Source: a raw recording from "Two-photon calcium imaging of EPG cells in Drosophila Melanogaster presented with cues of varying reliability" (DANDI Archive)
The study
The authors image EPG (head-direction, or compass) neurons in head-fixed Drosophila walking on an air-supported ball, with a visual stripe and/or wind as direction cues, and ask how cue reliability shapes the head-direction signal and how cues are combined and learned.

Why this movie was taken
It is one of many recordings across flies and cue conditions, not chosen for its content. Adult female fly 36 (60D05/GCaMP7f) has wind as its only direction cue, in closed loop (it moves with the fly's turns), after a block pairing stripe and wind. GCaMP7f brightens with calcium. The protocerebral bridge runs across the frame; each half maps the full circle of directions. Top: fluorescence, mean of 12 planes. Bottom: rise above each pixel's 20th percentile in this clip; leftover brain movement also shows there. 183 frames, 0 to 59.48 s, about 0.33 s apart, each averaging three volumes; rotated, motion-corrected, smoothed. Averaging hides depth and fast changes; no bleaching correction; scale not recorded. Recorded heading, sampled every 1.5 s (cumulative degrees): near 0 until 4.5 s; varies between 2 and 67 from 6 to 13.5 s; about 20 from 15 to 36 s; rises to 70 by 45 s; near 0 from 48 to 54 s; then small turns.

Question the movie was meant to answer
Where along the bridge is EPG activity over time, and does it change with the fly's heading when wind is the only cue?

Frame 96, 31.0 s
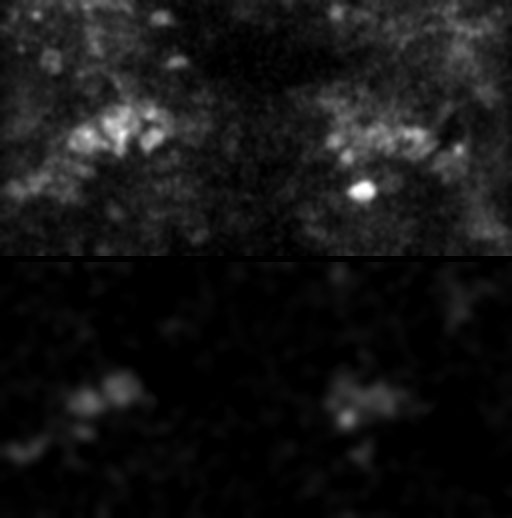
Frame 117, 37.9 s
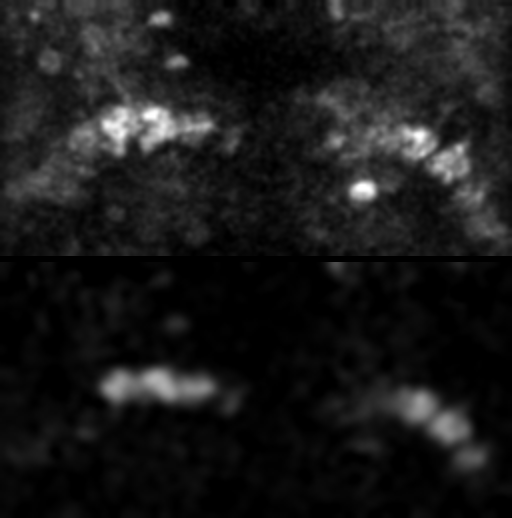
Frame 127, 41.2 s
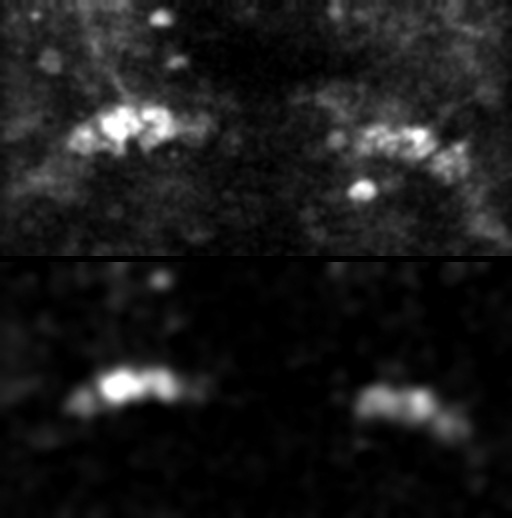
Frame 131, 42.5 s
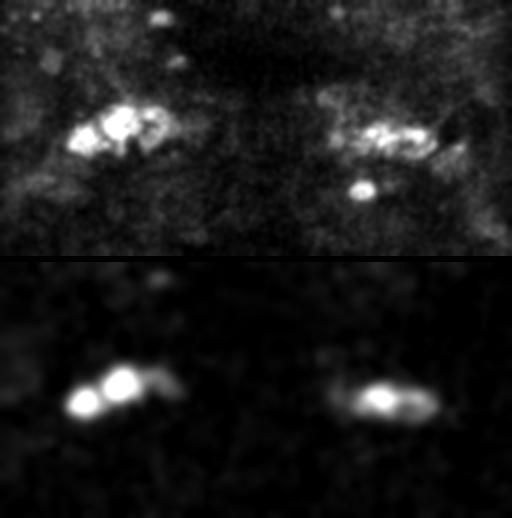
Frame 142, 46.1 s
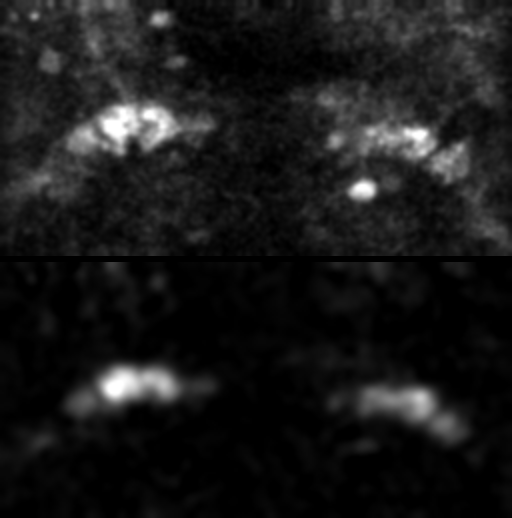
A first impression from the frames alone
A displaced weak bump sweeps back more than one glomerulus as it strengthens, with little sampled turning. Seen: at 37.3 s faint matched EPG activity sits in outer groups of one half and inner groups of the other. By 37.9 s GCaMP7f is strong over about three groups per half, more than one glomerulus back. Recorded heading is near 20 until 36 s and 16 at 37.5 s. Known: recurrent EPG circuits hold a bump, and ring neurons can reset it to a cue. Inference: a drifted weak memory may be corrected once drive returns, with wind as a candidate cue. A fast unsampled turn could look the same, and the bump moves again by 38.6 s, so the 37.9 s position is only a snapshot.

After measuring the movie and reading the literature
One fly's resting compass strays, then returns once
In one long stop by one fly, weak compass-cell activity reappeared in a displaced place and then returned close to its earlier position as it grew strong again, but the full sequence was seen once, could partly be chance, and does not show that wind caused it.

First, what is missing: heading is sampled every 1.5 s, wind was not switched off or rotated, and the count of restarts came out against a general rule. The full sequence was seen in one event of one fly.

EPG cells carry the fly's sense of direction as a bump, mapped on each half of the bridge. At the end of a long quiet spell, phase moved from 69 deg (given baseline) or 112 deg (local baseline, 95% +-49) at 37.3 s to 191 deg at 37.9 s. Both halves agree. Firmer evidence is earlier: at 29-32 s a localised weak bump sat near 45 deg while sampled heading was flat at 19. Early in the stop it had been at 187 deg, and after restart it averaged 186.

How much that match means is limited. Seven of 61 other five-frame strong stretches also fall within 10 deg of 187. Strong frames at similar interpolated heading span 107 to 217 deg, and just before the stop the bump was at 107-109. The intermediate frame is fitted by a mixture of its neighbours, so a sweep is not shown.

Across six movies, 4 of 13 rests had a sustained displacement over 45 deg. Only the main event returned at restart. One, in the same fly with stripe and wind, was back before restart; a wind-only rest in another fly stayed 63 deg off; a stripe-only rest ended 69 deg from its reference with heading changing. I had counted the last as a partial repeat and as evidence that wind is not required; both statements are withdrawn.

Processing could contribute. Averaging 12 planes hides depth, and across the restart one landmark brightened (112 to 157) and another dimmed (163 to 151), though two stayed steady. Averaging three volumes can blend two positions into one frame. Subtracting the 20th percentile moves the 37.3 s estimate by about 40 deg. The excerpt was chosen for turning, so rests are not sampled evenly. In-plane motion is at most 0.5 px.

My reading is that weak, poorly pinned activity wandered in a near-silent ring and the earlier offset was reinstated as activity rose, about 40%. The cause is untested. The source describes a stable bump at rest and leaves immobile moments out of its accuracy measures. The nearest opened result is drift and gain-related reset in mouse head-direction cells; what is left is one fly event with the cue loop on during a stop. Full-rate heading over many restarts, with air on and off, is the decisive test.

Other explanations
1. Wandering followed by movement with an ordinary turn, position matching by chance (about 25%). For: fast swings after 37.9 s escape the 1.5 s sampling; strong bumps sit within 30 deg of this position in 18 of 61 stretches; another displaced rest (rec_15981999, wind only) did not return. Against: sampled heading was 21 at 36.0 s and 16 at 37.5 s, and with the fitted but uncertain gain near -2 the shift needs about 40 to 60 deg out and back.

2. Broad or mixed onset rather than a displaced bump at 37.3 s (about 20%). For: +-49 deg range, mixture fit. Against: it does not account for the localised bump at 29-32 s.

3. Motion, focus or baseline artefact (about 10%). In-plane shift is at most 0.5 px. Four checked landmarks give a mixed result: cellR (254 to 258) and cellL (160 to 161) are steady across the restart, but cellTop rises from 112 to 157 and cell460 falls from 163 to 151, each several SD. Those may be real activity or a small change in depth, which was not measured.

4. Uncorrected path integration (about 5%): predicts that the drifted offset would persist, which it did not in this event.

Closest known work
Nearest opened: PMC10060160 (passages), mouse thalamic head-direction cells. Same: drift in darkness, and resets whose speed goes with network gain when a cue returns; the authors hypothesised that low gain makes the representation prone to shifts. Differs: the cue was removed and returned by the experimenter. What is left here is one fly event in which the cue loop stayed on while the animal stopped.

PMC5440168 (passages), fly EPG: drift from heading in darkness; a weaker, more variable bump when P-EN output is blocked. Not rest and restart.

PMC9729112 (passages), fly: plots bump amplitude against rotational speed, higher with speed. No displaced rest state.

PMC13450861 (passages), simulation of drift corrected by an anchor cue.

PMC12321575 (source, passages). Seelig and Jayaraman 2015 could not be opened; no paper on wind resetting EPG cells was found in the open collection.

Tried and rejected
Centroid of the strongest signal on each half: noisy in near-silent frames, replaced by whole-bridge phase with bootstrap. Travelling sweep versus two-frame mixture: not separable. Stripe-only movie as a repeat without wind: rejected after the rest-by-rest count. Second low restart there: phase not usable, halves disagree by 50 to 137 deg in most frames. Fitted gain near -2: not pursued, heading too sparse. In-plane motion and duplicate frames: checked. Landmark brightness as a depth check: mixed, not decisive.

